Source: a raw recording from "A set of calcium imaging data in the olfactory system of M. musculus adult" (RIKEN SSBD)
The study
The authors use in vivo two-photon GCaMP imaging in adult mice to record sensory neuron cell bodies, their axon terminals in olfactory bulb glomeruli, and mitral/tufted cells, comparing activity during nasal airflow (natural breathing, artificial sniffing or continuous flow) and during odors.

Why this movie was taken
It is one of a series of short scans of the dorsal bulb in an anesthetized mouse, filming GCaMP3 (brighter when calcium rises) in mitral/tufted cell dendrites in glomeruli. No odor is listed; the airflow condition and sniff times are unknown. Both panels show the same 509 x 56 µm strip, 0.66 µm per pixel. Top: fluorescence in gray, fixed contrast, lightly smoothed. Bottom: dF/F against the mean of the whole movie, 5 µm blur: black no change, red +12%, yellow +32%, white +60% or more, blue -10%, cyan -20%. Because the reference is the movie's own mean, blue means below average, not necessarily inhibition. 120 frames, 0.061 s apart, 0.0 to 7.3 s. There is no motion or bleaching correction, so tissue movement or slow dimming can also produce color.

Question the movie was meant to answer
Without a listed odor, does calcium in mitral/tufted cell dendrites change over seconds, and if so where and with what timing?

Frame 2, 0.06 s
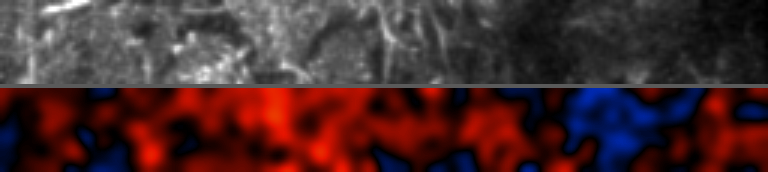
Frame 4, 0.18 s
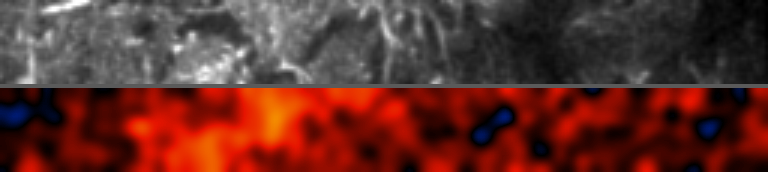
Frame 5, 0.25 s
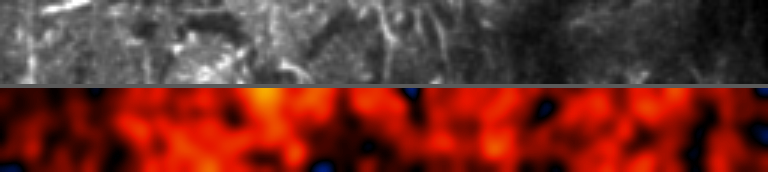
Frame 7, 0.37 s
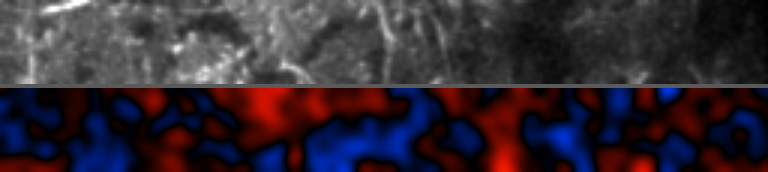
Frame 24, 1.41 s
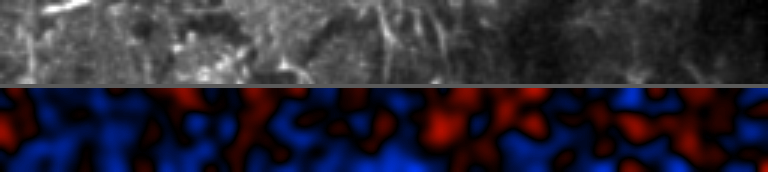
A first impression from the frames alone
One glomerulus-sized territory has a calcium episode without its neighbours. Seen: at 0.80 s the bright end is uniformly raised (about 10% at its crest, per notes) while the adjacent granular tuft and the dim territory are at or below average. The edge is abrupt. It stays weakly raised until about 1.0 s, longer than one 0.36 s pulse. The same border returns at 7.30 s. Established: GCaMP3 decay alone is shorter than this, and mitral/tufted cells sharing a glomerulus can fire long synchronized bursts. Inference: a locally generated burst of one glomerulus, separate from the rhythm. A breath-locked input or uniform light change would not stop at this border.

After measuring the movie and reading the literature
One glomerulus rises while most neighbours stay quiet
In an anesthetized mouse with no odor listed, one patch of the olfactory bulb about the size of a glomerulus, a single smell-input unit, brightened for about half a second while most of its neighbours stayed near average, and one patch in each of two other scans did the same.

Mitral and tufted cells send their apical dendrites into single glomeruli (established), so a dendritic patch that brightens alone may show one smell channel acting by itself. No breathing record, airflow block or nerve block exists for this movie, so the cause cannot be tested. What can be tested is whether the patch is real and alone.

It is real. Between about 0.6 and 1.05 s the outer 88 µm rises to 12% above its mean, about 13 times the noise of that mean, with at most 0.2 µm of in-plane movement and equal change in dim and bright pixels. It is mostly alone: over frames 12-15 it averages 10.3% while its adjacent neighbour averages 1.0% and the dim territory -2.3%, although one further territory reaches 6.2% in frame 13. The exclusive part lasts only about 0.68-0.92 s, because neighbours rise again in the tail.

The border lies at 86-91 µm in this event and at the end of the movie, with one outlier elsewhere. Activity correlates at 0.90 within each side and 0.44 across. That this is a glomerulus is inferred from size and border.

One rule applied to 18 territories in three strips found 7 rises and 2 falls. Four of the 7 are mainly confined to one territory, in 3 of 18 territories, one in each strip; three are shared and do not count. Another rule missed this event, and 6.7% of simulations with the territory's own autocorrelation reach such a peak, so it may be the top of an ongoing independent fluctuation.

The first reader called it a local burst because breath-driven input would not stop at a border. That does not follow, since glomeruli can differ in breath-driven input. The territory reaches half-rise at 0.61 s, 40-90 ms after three others in the shared pulse, then outlasts it. Ten hand-picked onsets were not significantly locked to the rhythm (p 0.12), which neither proves nor excludes a breath trigger. Territories with picked rises do follow the rhythm less, even with event frames left out (0.19 against 0.45 of variance, p 0.007), but this was tested after the fact, includes shared rises, and has exceptions.

The nearest paper opened, PMC7378796, shows odor-free sniff locking that varies among cells, as averages. I found no open paper with isolated single-glomerulus output episodes in vivo without odor, but the probable source could not be opened. Recording and blocking airflow while imaging sensory terminals and output together would separate a strong sniff response from a local burst.

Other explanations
1. One strong or late inhalation-driven response of this glomerulus, including trace odor in the air: about 50% as the cause within the best explanation. For: rise within 40-90 ms of the neighbours' shared pulse; A's rhythm lags by about 27 ms. Against: rhythm-subtracted onsets of 10 hand-picked events are not significantly phase-locked (R 0.46, p 0.12). An earlier significant result (R 0.59, p 0.02) used unsubtracted traces and is biased toward locking. Neither decides.
2. Locally generated glomerular burst: about 25% as the cause. For: border, weak rhythmicity. Against: no input block, starts with a pulse.
3. Top of ongoing independent slow fluctuation rather than a distinct event: compatible with 1 and 2. For: 6.7% of simulations; A falls as far as it rises in the six-frame measure (7.8 against -7.6). Against: rises outnumber falls 7 to 2 across territories.
4. Slow GCaMP3 decay plus summation: likely adds to duration. A pulse-train fit (R2 0.82, about 25 parameters, residuals up to 5%) is not decisive.
5. Axial motion: about 5%; change equal in dim and bright pixels, but axial motion not measured.
6. Local blood-flow change: about 5%; no red channel.
7. Noise, display or splicing: under 2%.

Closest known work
NEAREST, opened: PMC7378796 (passages read): two-photon GCaMP6f without odor in anesthetized mice; 90-100% of sensory terminal glomeruli, 67.5% of tufted and 17.8% of mitral cells lock to sniffing. Same: odor-free activity with variable breath coupling. Left as new: a single unaveraged episode mainly confined to one territory of output dendrites, 4 in 3 strips.
PMC3610170 (passages read): mitral/tufted GCaMP2 and GCaMP3-era glomerular signals with clear sniff modulation in clean air, treated largely as bulb-wide. The indicator of its two-photon part was not checked.
PMC6597857 (passages read): clean-air inhalation responses in 9.5% of superficial tufted and 0 of 89 mitral cells; baseline of cells can fluctuate. Cells, not glomeruli.
PMC3166066 (passages read): blocking the olfactory nerve did not significantly alter spontaneous bulb unit activity in rats. No imaging.
PMC5776129 (passages read): spontaneous tufted bursts and mitral long-lasting depolarizations in slices; its references include Schoppa and Westbrook 2001 and Hayar 2005 on intraglomerular synchrony (titles only).
PMC7244196 (passages read): synchronized idle activity of accessory bulb mitral ensembles, far slower.
Not openable: PMC6772924, PMC2394498.

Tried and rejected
In-plane motion at most 0.2 µm; no repeats; no brightness dependence.
Could processing make it? The 5 µm color blur and gray smoothing can soften a border but cannot make an 88 µm patch; the values come from the gray panel, not the color. The movie-mean reference sets the zero, so 'average' and 'below' in neighbours are relative and A's lows may be its baseline. A 7.3 s excerpt cuts the second rise and starts with all territories high. Averaging over hand-drawn bounds was varied for A only.
Event counts depend on the rule, so no rate is claimed. The six-frame rule of a check missed A. Phase-locking held only in the biased version. A first rhythm comparison included event frames and was replaced by a check.
Ten searches: checks.

